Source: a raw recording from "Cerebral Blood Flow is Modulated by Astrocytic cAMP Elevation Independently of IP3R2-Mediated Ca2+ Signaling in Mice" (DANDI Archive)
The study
The authors ask whether a rise in cAMP in mouse cortical astrocytes, which wrap the brain's blood vessels, changes vessel diameter, and whether this needs calcium release through the IP3 receptor type 2 (IP3R2). AAV delivers bPAC, a bacterial enzyme that makes cAMP under blue light, to astrocytes.

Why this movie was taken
It is one of many recordings in IP3R2 knockout and wild-type mice given a blue-light pulse; it was not chosen for what it shows and may be uneventful. An awake female IP3R2 knockout, 14 weeks, with bPAC is filmed from above over somatosensory cortex with a one-photon macroscope. Left: fluorescence of Pink Flamindo in astrocytes, brighter when cAMP rises; vessels are dark and single cells are not resolved. Right: smoothed brightness change from the first 18 s (mid-grey none, white +12%, black -12%). Blue light is on from 18.9 to 19.9 s; the even flash then is light leaking into the camera. The clip runs 0 to 119.2 s, 150 frames about 0.8 s apart, each averaging 4 raw frames (5 Hz). Motion and bleaching are uncorrected; blood volume, movement and bleaching also alter brightness. Scale not recorded; the picture may be rotated or mirrored.

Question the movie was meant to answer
Does astrocyte indicator brightness or the appearance of the vessels change after the blue-light pulse in a mouse lacking IP3R2, and if so when, where and for how long?

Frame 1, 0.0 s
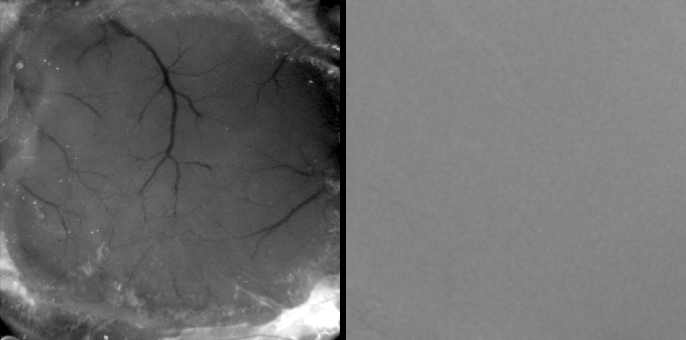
Astrocytes across the mouse's somatosensory cortex are at rest, before any blue light, and Pink Flamindo in their cytoplasm gives a diffuse glow that sums many cells and their fine processes. Pial vessels cross this sheet as branching dark trees, because blood carries no indicator and haemoglobin absorbs light. A large trunk gives off progressively finer branches over the middle of the window, with smaller trees entering from its edges; shape alone does not tell me which are arteries and which veins.

Astrocyte endfeet sheathe the vessels that penetrate and run through the cortex, and in other work their signals can change the tone of arteriolar smooth muscle and of pericytes. Much of that work centres on calcium released from the endoplasmic reticulum through IP3R2, which this animal lacks. When lit, bPAC should convert ATP to cAMP inside astrocytes, testing whether cAMP can act on vessels without that calcium route.

For now the brightness map is almost uniformly mid-grey, including the central parenchyma, so indicator signal sits at its baseline. A barely visible pale trace along the main trunk probably reflects slight brain movement or a small fluctuation in vessel calibre in this awake mouse, rather than cAMP.

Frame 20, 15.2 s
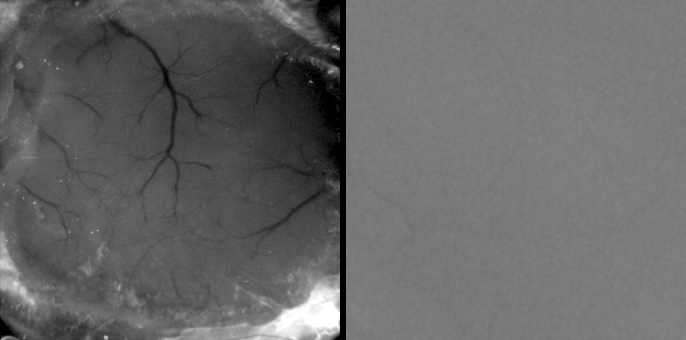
The astrocytes stay at resting cAMP through the last seconds before the light pulse. The Pink Flamindo map remains close to mid-grey, with only a faint, even shift from slightly above baseline at the start to slightly below it now. This shift is not a smooth decline, since the sheet dims and partly recovers from one moment to the next. Small swings in cortical blood volume, which absorb more or less of the fluorescence, probably combine with some bleaching to produce it; nothing points to local astrocyte signalling.

The pial vessels already fluctuate on their own. At 13.6 s the main trunk, and more faintly the large tree entering at the edge, turn pale as the whole sheet brightens by under 1%; by 15.2 s the sheet has dimmed and those traces are gone. One small vessel near the window's edge is pale at 12.8 s and dark at 15.2 s. The brain surface does not measurably shift meanwhile, so brief swings in blood filling or oxygenation fit better than movement. Any response to bPAC will have to outlast and exceed these fluctuations.

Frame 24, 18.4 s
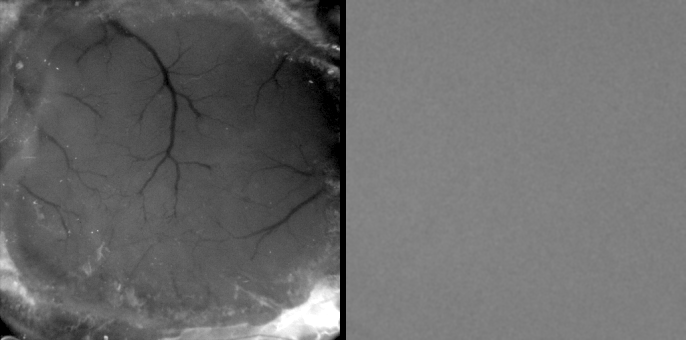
The astrocytes remain at resting cAMP up to the last moment before the blue light, with no sign of local signalling. Pink Flamindo brightness dips slightly around 16.0 s, then returns to about its baseline by 18.4 s, evenly across parenchyma and vessels. Bleaching cannot reverse like this, so it contributes little to the recent dip. A small swing in cortical blood volume is a reasonable guess, though a fluctuation in illumination would look much the same. A spontaneous cAMP change in all astrocytes at once is less likely, but brightness alone cannot exclude it.

The dark trace along the small edge vessel is gone by 16.0 s, and the pial trees keep their calibre as far as this view resolves. That vessel therefore did not begin a lasting dilation or constriction. The cortex enters the bPAC test with a steady baseline, against which even a modest, sustained response should stand out.

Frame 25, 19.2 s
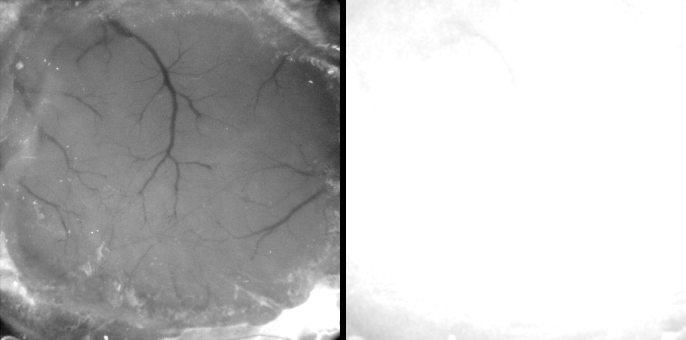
Blue light now reaches the astrocytes, so any bPAC they express should be starting to convert ATP to cAMP, but this frame cannot show whether it does. The whole field brightens within one 0.8 s step and drives the map to its white limit across parenchyma, vessels and the tissue at the window's edge. That is the expected light leak, which swamps any Pink Flamindo signal. In other work bPAC starts making cAMP soon after illumination, but cAMP needs time to build up, so the indicator must be read after the light goes off.

The pial trees keep their layout and calibre as far as this view resolves. The upper main trunk brightens slightly less than the tissue around it, probably because haemoglobin absorbs blue light strongly and returns less of the flash; I would not read this as dilation. The useful comparison will be with the steady pre-pulse baseline.

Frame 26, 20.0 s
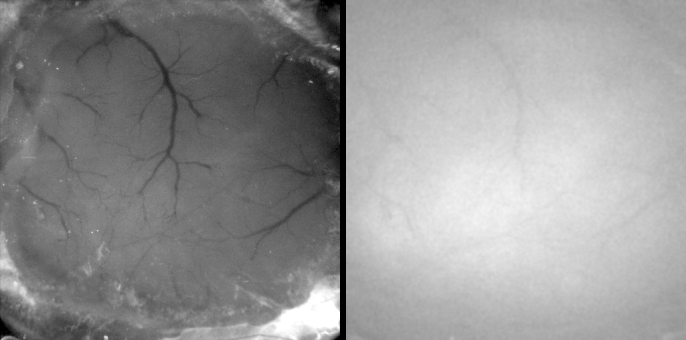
The astrocytes may be starting to build up cAMP, but this frame cannot prove it. With the pulse ending at 19.9 s, Pink Flamindo brightness has dropped from the white limit yet stays well above baseline across the whole window. It is highest over the lower-middle parenchyma, about 10% up, and weaker toward the margins. bPAC activity, stronger where expression or light is greater, would give such a pattern. Part is probably the last of the light leak, since this averaged frame probably includes the end of the pulse. Direct brightening of the indicator by blue light is a weaker alternative: in cultured cells without bPAC, blue light raised Pink Flamindo little (PMC5544736).

The main trunk and some smaller pial vessels brighten less than the tissue around them, as expected where blood absorbs light. Their calibre is unchanged as far as this view resolves, so no dilation or constriction is evident. A cAMP signal should persist or grow now the light is off; leak should vanish.

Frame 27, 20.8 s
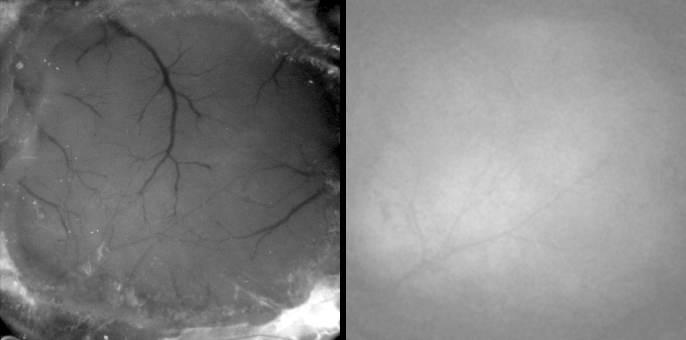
The astrocytes probably now hold raised cAMP: Pink Flamindo stays well above baseline though the blue light is off and leak can no longer contribute. The sheet dims from 20.0 s, most toward the margins, as leak drops out, leaving the signal strongest over the lower-middle parenchyma. Uneven bPAC expression or blue light could explain that focus. A brief light-driven brightening of the indicator itself is still possible, and persistence will decide.

One pial tree now darkens relative to its surroundings, its fine branches converging toward the window's lower edge, while the main trunk's darker trace has nearly gone. Because blood lacks indicator and absorbs light, this fits that tree widening or filling with more blood. It is pale in the raw view, as arteries often are, so early arterial dilation is my best guess. Blue light alone dilates surface arterioles but not veins in mice without light-sensitive proteins (PMC5290324), so this need not come from astrocyte cAMP. The brain surface does not measurably shift, and the lines lack paired pale and dark edges, which argues against movement. I treated the vessel traces at 20.0 s as absorption of leak light; this tree's faint trace there may have been the start of this change.

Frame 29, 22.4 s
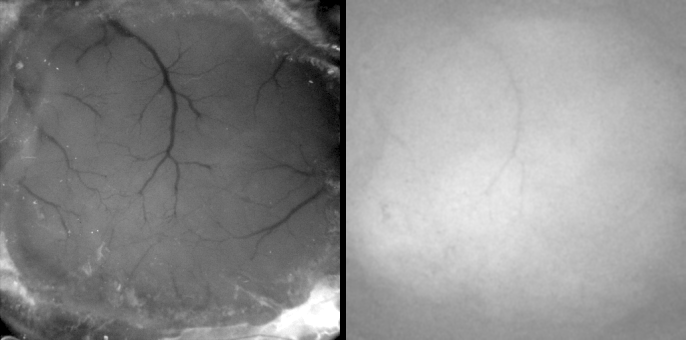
The astrocytes are probably still accumulating cAMP: Pink Flamindo brightens through 21.6 and 22.4 s, more than a second after the blue light ended. The rise is highest over the lower-middle parenchyma and now spreads broadly across the window, weaker at the margins. Leak cannot grow in the dark, and brief light-driven brightening of the indicator should fade, so bPAC still making cAMP faster than it is broken down fits better. A fall in blood volume could add to the rise, but would not easily explain all of it.

The pale tree that darkened at 20.8 s recovers in steps: its trace is about half as strong at 21.6 s and close to gone at 22.4 s. With its first sign at 20.0 s, the darkening lasts two to three seconds, a plausible span for a brief arterial dilation but not for a lasting response. The main trunk and its lower branches instead stand out faintly, though still above baseline. They brighten less than the astrocyte-rich tissue around them, which need not mean widening, and any change in their width is too small to see.

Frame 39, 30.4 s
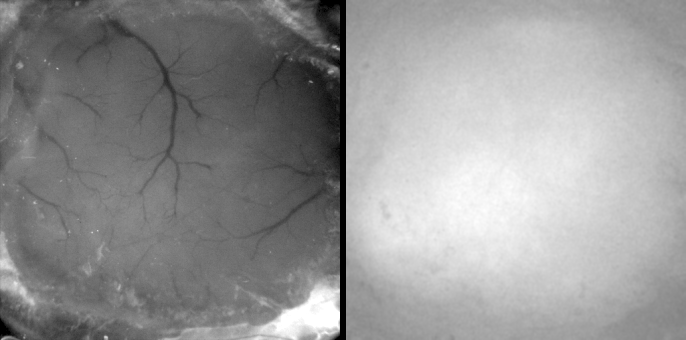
The astrocytes probably keep their cAMP raised: Pink Flamindo remains well above baseline more than 10 s after the blue light ended. Brightness stays nearly level to 28.8 s, with small swings, then is higher at 30.4 s, strongest in the same lower-middle parenchyma at about 11% above baseline. Such persistence makes a brief light-driven brightening of the indicator unlikely, and suggests that cAMP production at least balances breakdown by phosphodiesterases. The fixed focus fits local differences in bPAC expression or light dose better than a wave spreading between cells.

The main trunk's faint dark trace wavers, then nearly vanishes by 30.4 s, so the trunk shows no clear lasting widening. Its loss alongside the last brightening, without any measurable shift of the brain surface, could mean that slightly less blood is absorbing light, adding to the indicator signal. Smaller vessel traces come and go as before the pulse, and no pial tree visibly changes calibre in this IP3R2 knockout.

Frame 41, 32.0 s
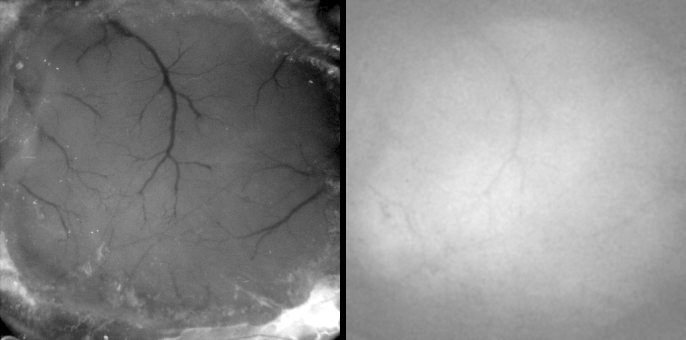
The pial vessels probably take on a little more blood, while the astrocytes seem to keep their cAMP raised. Between 31.2 and 32.0 s the whole sheet dims slightly. At the same time the main trunk and its lower branches, the small tree entering beside the lower-middle focus, and more faintly other trees reappear as thin dark traces. This is the reverse of 30.4 s, and supports my guess there that blood absorption rides on top of the indicator signal. A sudden loss of cAMP should not outline vessels so selectively.

Single dark lines across several trees fit slight widening, filling or lower blood oxygenation better than a sideways shift, which should leave paired pale and dark edges. Sharper focus is unlikely too, because it should make the trunk look narrower, and it does not. No calibre change is visible by eye. Pink Flamindo stays well above baseline with the same focus; whether the traces persist will separate a vascular response from a passing fluctuation.

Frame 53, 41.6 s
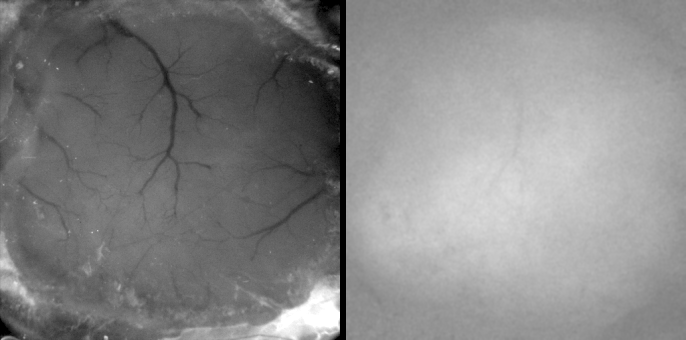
The astrocytes have probably passed their cAMP peak. Pink Flamindo declines unevenly between 32.0 and 41.6 s, to clearly below its level at 30.4 s but still above baseline, and the margins approach baseline while the lower-middle focus persists. After a flash, bPAC activity fades in the dark with a time constant near 10 s (PMC8522238), so phosphodiesterases may now remove cAMP faster than the fading enzyme makes it. Bleaching or a slow rise in blood volume could also contribute to the decline.

The dark vessel traces of 32.0 s deepen to about 33 s and then fade, so they were a passing fluctuation rather than a lasting response. The main trunk's trace is faint by 36.8 s, its upper part turns pale at 38.4 s as the sheet briefly brightens, and it darkens again at 40.0 s as the sheet dims. This pairing, without a measurable brain shift, fits spontaneous swings in blood filling or oxygenation laid over the slower indicator signal. Beneath the swings the trunk averages about 2% wider than before the pulse, too little to separate from the brightening of the tissue around it.

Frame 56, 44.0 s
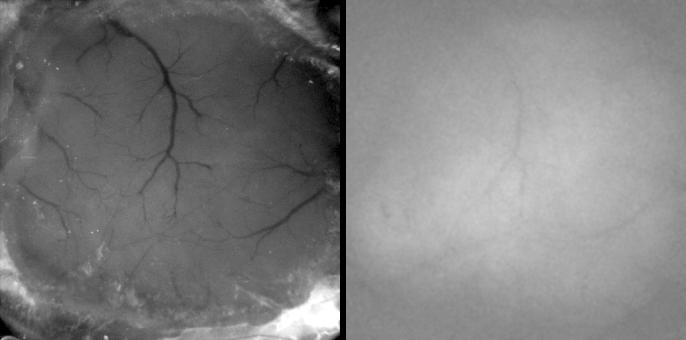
The pial vessels probably go through another brief swing in blood filling or oxygenation, while the astrocytes still hold some of their raised cAMP. The main trunk's dark trace fades through 42.4 and 43.2 s with the sheet nearly level. By 44.0 s the whole sheet dims in one step, and the trunk, its lower branches, the pale tree and, more faintly, the large tree entering beside the lower-middle focus stand out as thin dark lines. Phosphodiesterases would be unlikely to clear cAMP across the sheet within 0.8 s, so most of this dimming is probably extra absorption by blood.

The same pairing occurred at 32.0 and 40.0 s, and its reverse, a brighter sheet with a pale trunk, at 13.6 s before the pulse. That points to recurring spontaneous vasomotion rather than a lasting response to bPAC. The brain surface does not measurably shift, so movement is an unlikely cause here. No calibre change is evident by eye. Pink Flamindo remains above baseline over its usual focus, with the margins close to baseline.

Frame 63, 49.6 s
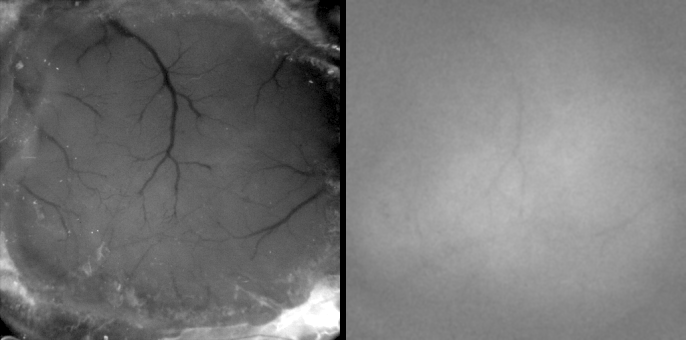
The astrocytes are probably still losing cAMP slowly, while the pial vessels pass through another swing in blood filling. The main trunk's dark trace fades by 44.8 s and is gone at 45.6 s as the sheet brightens slightly. The sheet then dims from 46.4 s; the trunk's branches reappear faintly at 47.2 s and again from 48.8 s. By 49.6 s the trunk, the large tree beside the lower-middle focus and a small tree nearer the window's edge all show as thin dark lines.

This repeats the earlier pairing of dim sheet and dark vessels, at irregular intervals of several seconds, as spontaneous vasomotion could produce. Comparing like phases helps: with vessels outlined both times, the sheet is dimmer at 49.6 s than at 44.0 s. That fits phosphodiesterases clearing cAMP, although bleaching or a larger blood swing could contribute. Pink Flamindo stays above baseline on both sides of the lower trunk, with the margins near baseline, and no vessel visibly changes calibre.

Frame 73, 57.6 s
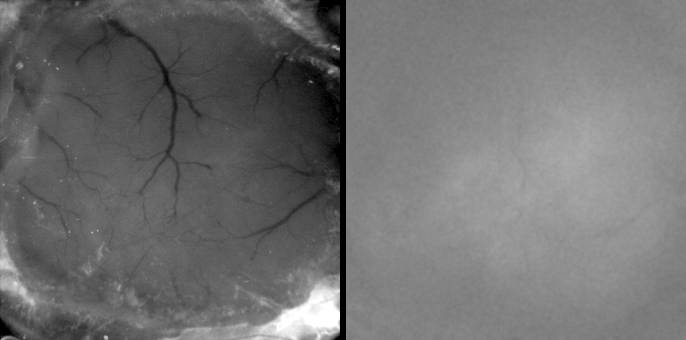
The astrocytes are probably still losing cAMP, with only part of the earlier rise left. Pink Flamindo holds nearly level from 49.6 s and lifts slightly to 54.4 s, then dims quickly to 57.6 s, when much of the margin is near baseline and two weak patches remain on either side of the lower trunk. The patch toward the large edge tree now outlasts the other, so clearance is uneven. Local differences in bPAC activity or phosphodiesterase could explain this; regional blood filling could too.

The vessel traces weaken at 51.2 s and are gone by about 53 s as the sheet brightens a little, so the pairing of brighter sheet and fainter vessels holds here too, and the plateau is probably a swing in blood absorption hiding continued cAMP loss. By 57.6 s short stretches of the trunk's branches and the large edge tree reappear, fainter than at 49.6 s although the sheet is dimmer. A larger pial swing therefore explains this decline poorly, and even bleaching alone would not shift the focus. No pial vessel lastingly changes calibre by eye.

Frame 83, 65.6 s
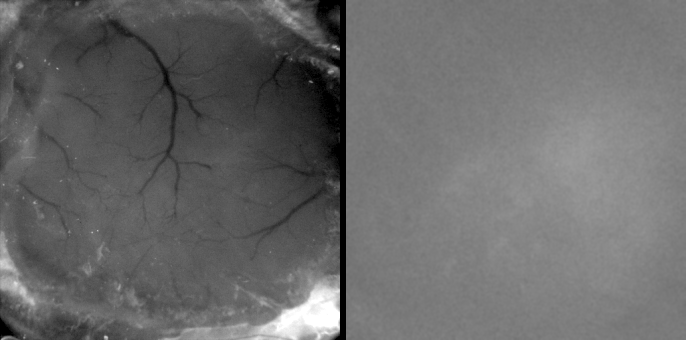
The astrocytes have probably lost most of the cAMP they gained, and the remainder is concentrated in one patch of parenchyma between the main trunk and the large edge tree. Pink Flamindo recovers slightly at 59.2 s, then falls unevenly to its dimmest since the pulse at 65.6 s. The patch on the other side of the trunk has almost merged with its surroundings, and the margin near the trunk's origin is at or perhaps just below baseline. Phosphodiesterases outpacing the residual bPAC would explain the fall. A dip below baseline would instead need bleaching or more absorption by blood, so brightness no longer tracks cAMP alone.

The trunk's dark trace turns pale along its upper part at 59.2 s, vanishes by 60.0 s and returns only faintly pale at 64.0 s, which fits brief narrowing or movement. At 65.6 s the sheet is dim with no vessels outlined, further weakening pial filling as the cause. No lasting calibre change is visible.

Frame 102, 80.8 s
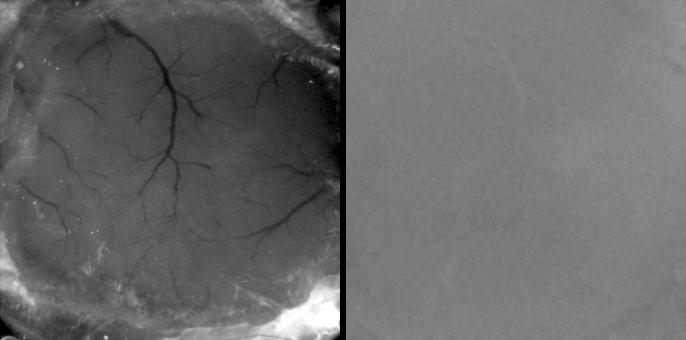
The astrocytes have probably lost nearly all the extra cAMP, while a brief event affecting most of the dark pial trees passes over this slow decline. The Pink Flamindo patch between the main trunk and the large edge tree weakens to 73.6 s and is barely distinguishable by 80.8 s, with most of the sheet near baseline. Phosphodiesterases clearing cAMP after bPAC has shut off would give this decay, although bleaching blurs its true endpoint.

From 74.4 to 76.0 s the sheet brightens and the trunk and most other trees turn pale. The traces weaken at 77.6 s, return more weakly at 78.4 to 79.2 s and leave a faint trunk trace at 80.8 s. The brain surface shifts slightly as this happens and streaks appear along the window's edge, so the awake mouse probably moved. Blur alone should make the trunk look wider as it pales, yet its width hardly changes, so its blood probably absorbs less light, through emptying or higher oxygenation. In other work, haemoglobin in large cerebral veins falls early at locomotion onset (PMC11931294). Coming almost a minute after the pulse and reversing within seconds, the event is unlikely to be a direct bPAC response.

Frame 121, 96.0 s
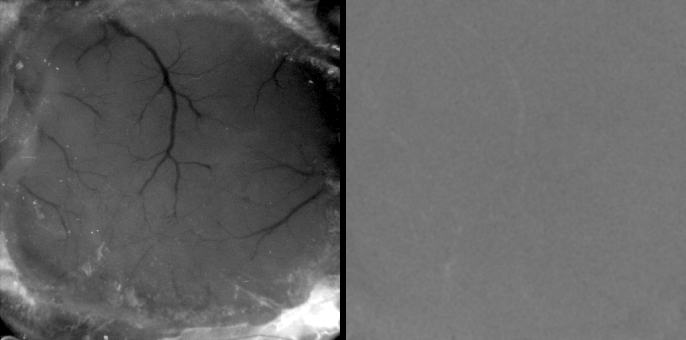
The astrocytes have probably returned to about resting cAMP. The last faint Pink Flamindo patch, between the main trunk and the large edge tree, is still just detectable at 88.0 s and blends into the sheet by about 90 to 91 s, roughly 70 s after the pulse. By 96.0 s the parenchyma is even and about 1% below baseline. Phosphodiesterases clearing the remaining cAMP explain the loss of the patch, while bleaching or slightly more blood probably explains the even undershoot; together they hide exactly when cAMP reached rest.

The pial vessels keep fluctuating over this decline. At 84.0 to 84.8 s the trunk, side branches and several edge trees turn pale as the sheet brightens; the traces are weaker at 85.6 s and gone by 87.2 s. The window's edge brightens less than at 76.0 s and the brain surface shifts only slightly, so brief narrowing, emptying or better oxygenation of the blood is more plausible here, though movement remains possible. The trunk is faintly pale again at 96.0 s on a dim sheet, and no lasting calibre change is visible.

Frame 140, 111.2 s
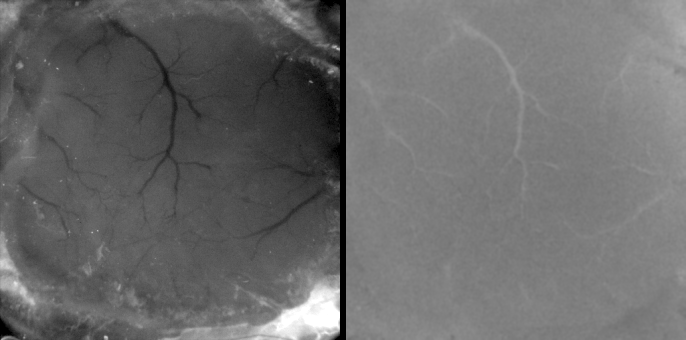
The astrocytes probably stay near resting cAMP. Pink Flamindo is even and slightly below baseline from 96.0 to 106.4 s, with no return of the lower-middle focus.

A separate event then begins between 106.4 and 108.8 s. The sheet brightens by about 1%, the trunk turns pale, and by 111.2 s nearly every pial tree is outlined. The strongest brightening lies along the dark margin beyond the small edge tree, with streaks there, and the brain surface shifts slightly, so the mouse probably moved. Movement alone does not explain the vessels. Blur should broaden the trunk as it pales, but its width hardly changes, and evenly added light would pale it far less than this. Less absorption by the blood, through emptying, constriction or higher oxygenation, fits better. In other work, running onset brings an apparent fluorescence rise of about 1% even with plain GFP, linked to vessel constriction (PMC12119086).

No vessel visibly narrows, and an onset nearly 90 s after the pulse makes a direct bPAC effect unlikely.

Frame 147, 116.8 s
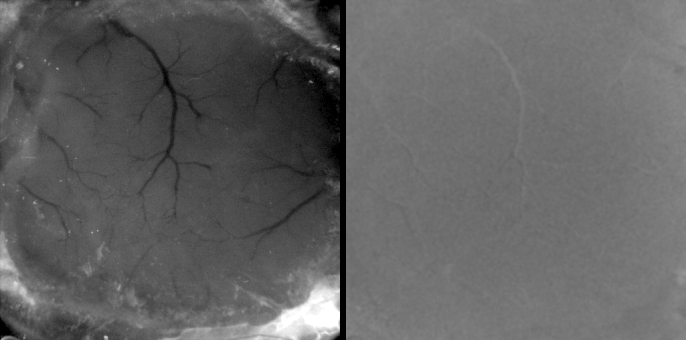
The pial vessels pass through a second brief swing, while the astrocytes probably stay near resting cAMP. The pale traces over nearly all the trees fade by 112.8 s, return at 115.2 s as the whole sheet brightens, then fade again. By 116.8 s the sheet is slightly below baseline, with the trunk still faintly pale. Pink Flamindo shows no lower-middle focus, so renewed bPAC-driven cAMP is unlikely.

One small edge tree, almost unmarked at 111.2 s, turns pale at 115.2 s and faintly dark at 116.8 s. The brain surface shifts slightly around 114.4 to 115.2 s, so the mouse probably moved again. Brief emptying and refilling of the vessels with that movement fits, but for this thin tree the shift itself could contribute, and the frames cannot separate them.

No vessel visibly changes calibre for long. In this IP3R2 knockout, the one sustained response after the pulse remains the slow indicator rise and decay, without a lasting vascular change detectable by eye.

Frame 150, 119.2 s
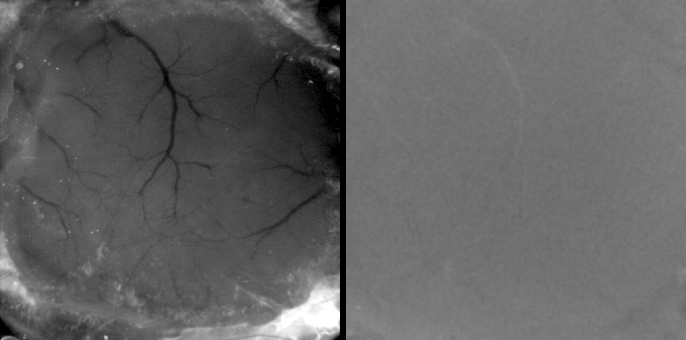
The astrocytes end the recording at about resting cAMP, with Pink Flamindo even, slightly below baseline and without its former lower-middle focus. The last two seconds bring only another small fluctuation: the sheet lifts at 118.4 s as the trunk and the large edge tree turn slightly paler, then dims again by 119.2 s. The small edge tree loses its faint dark trace and partly regains it, so its sign change at 116.8 s belongs to this flicker and is weak evidence for narrowing and refilling.

The trunk stays faintly paler than its surroundings. Slight narrowing could do this, as could bleaching that dims indicator-rich tissue more than blood-filled trunk; no calibre change is visible.

Without IP3R2, the astrocytes still showed an indicator rise lasting roughly 70 s, probably bPAC-made cAMP. This single recording shows no clear lasting vascular response, but cannot exclude a small one or assign its absence to missing IP3R2 without wild-type and bPAC-free controls.

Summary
Astrocytes ensheathe cortical vessels with their endfeet. In other work their signals can alter arteriolar tone, often through IP3R2-dependent calcium release, which this mouse lacks. Here bPAC lets blue light make cAMP in astrocytes directly, and Pink Flamindo reports it.

From 0 to 18.4 s the astrocytes stayed near baseline, with small even fluctuations of under 1%. The 19.2 s frame is dominated by light leak. Pink Flamindo remained raised at 20.8 s, grew through 22.4 s, and peaked near 30.4 s, about 11% up in the lower-middle parenchyma. It had fallen by 41.6 s, was weak and patchy by 65.6 s, and was barely detectable at 80.8 s. The last patch merged with the sheet by about 90 s. The likely cause is bPAC making cAMP, its activity fading over roughly ten seconds in the dark (PMC8522238), and phosphodiesterases then clearing it, although bleaching and blood absorption distort the time course. The pial trees flickered for seconds at a time, before and after the pulse, without visible lasting calibre change.

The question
The movie answers partly. Indicator brightness clearly changed: it rose after the pulse (20.8 to 30.4 s) across most of the window, was weaker at the margins, and decayed over roughly 70 s (41.6, 65.6, 80.8 s). The vessel answer is less certain. One pale tree darkened at 20.0 to 21.6 s, most at 20.8 s; other changes, as at 13.6, 32.0, 49.6, 76.0 and 111.2 s, were also brief. The main trunk averaged about 2% wider and slightly darker than its surroundings while the indicator was high, too little to separate from the tissue's own brightening, and ended slightly pale (119.2 s) without visible narrowing. I see no clear lasting vascular response, but small calibre changes would be missed. One wild-type recording showed an indicator rise of similar duration, but single recordings cannot show what IP3R2 contributes, and without a bPAC-free control the movie cannot prove that bPAC caused the rise.

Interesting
1. One pale pial tree, possibly arterial, darkened selectively for two to three seconds around 20.8 s while the main trunk's dark trace faded. The brain did not measurably shift, so a fast arterial dilation is plausible, perhaps from blue light relaxing arteriolar muscle directly, which spares veins (PMC5290324), or from startle. A wild-type recording shows a similar brief darkening of a fine tree, so it need not depend on IP3R2; another recording of this mouse did not show it as an isolated event. Confidence is moderate that it is vascular, low on its cause. Pulses in bPAC-free mice, with a plasma dye and faster imaging, would test it.

2. The indicator focus was not constant: early signal peaked in the lower-middle parenchyma, but from about 55 s the strongest patch, and the last, lay between the main trunk and the large edge tree. Astrocyte regions may differ in bPAC level or phosphodiesterase activity. The shift is fairly certain, its cause is not. Expression mapping and a phosphodiesterase inhibitor would help.

3. Vessels darkened as the sheet dimmed (32.0, 44.0, 49.6 s) and paled as it brightened (13.6, 76.0, 84.8 s), a pairing as strong before the pulse as after it. Spontaneous swings in blood filling or oxygenation are likely. The darkenings came without brain shift; the strongest palings (76.0, 111.2 s) came with small shifts, but the trunk paled without broadening, so blur is not the cause and movement-linked venous emptying is plausible. Simultaneous haemoglobin reflectance, motion tracking and pupil recording would separate these.

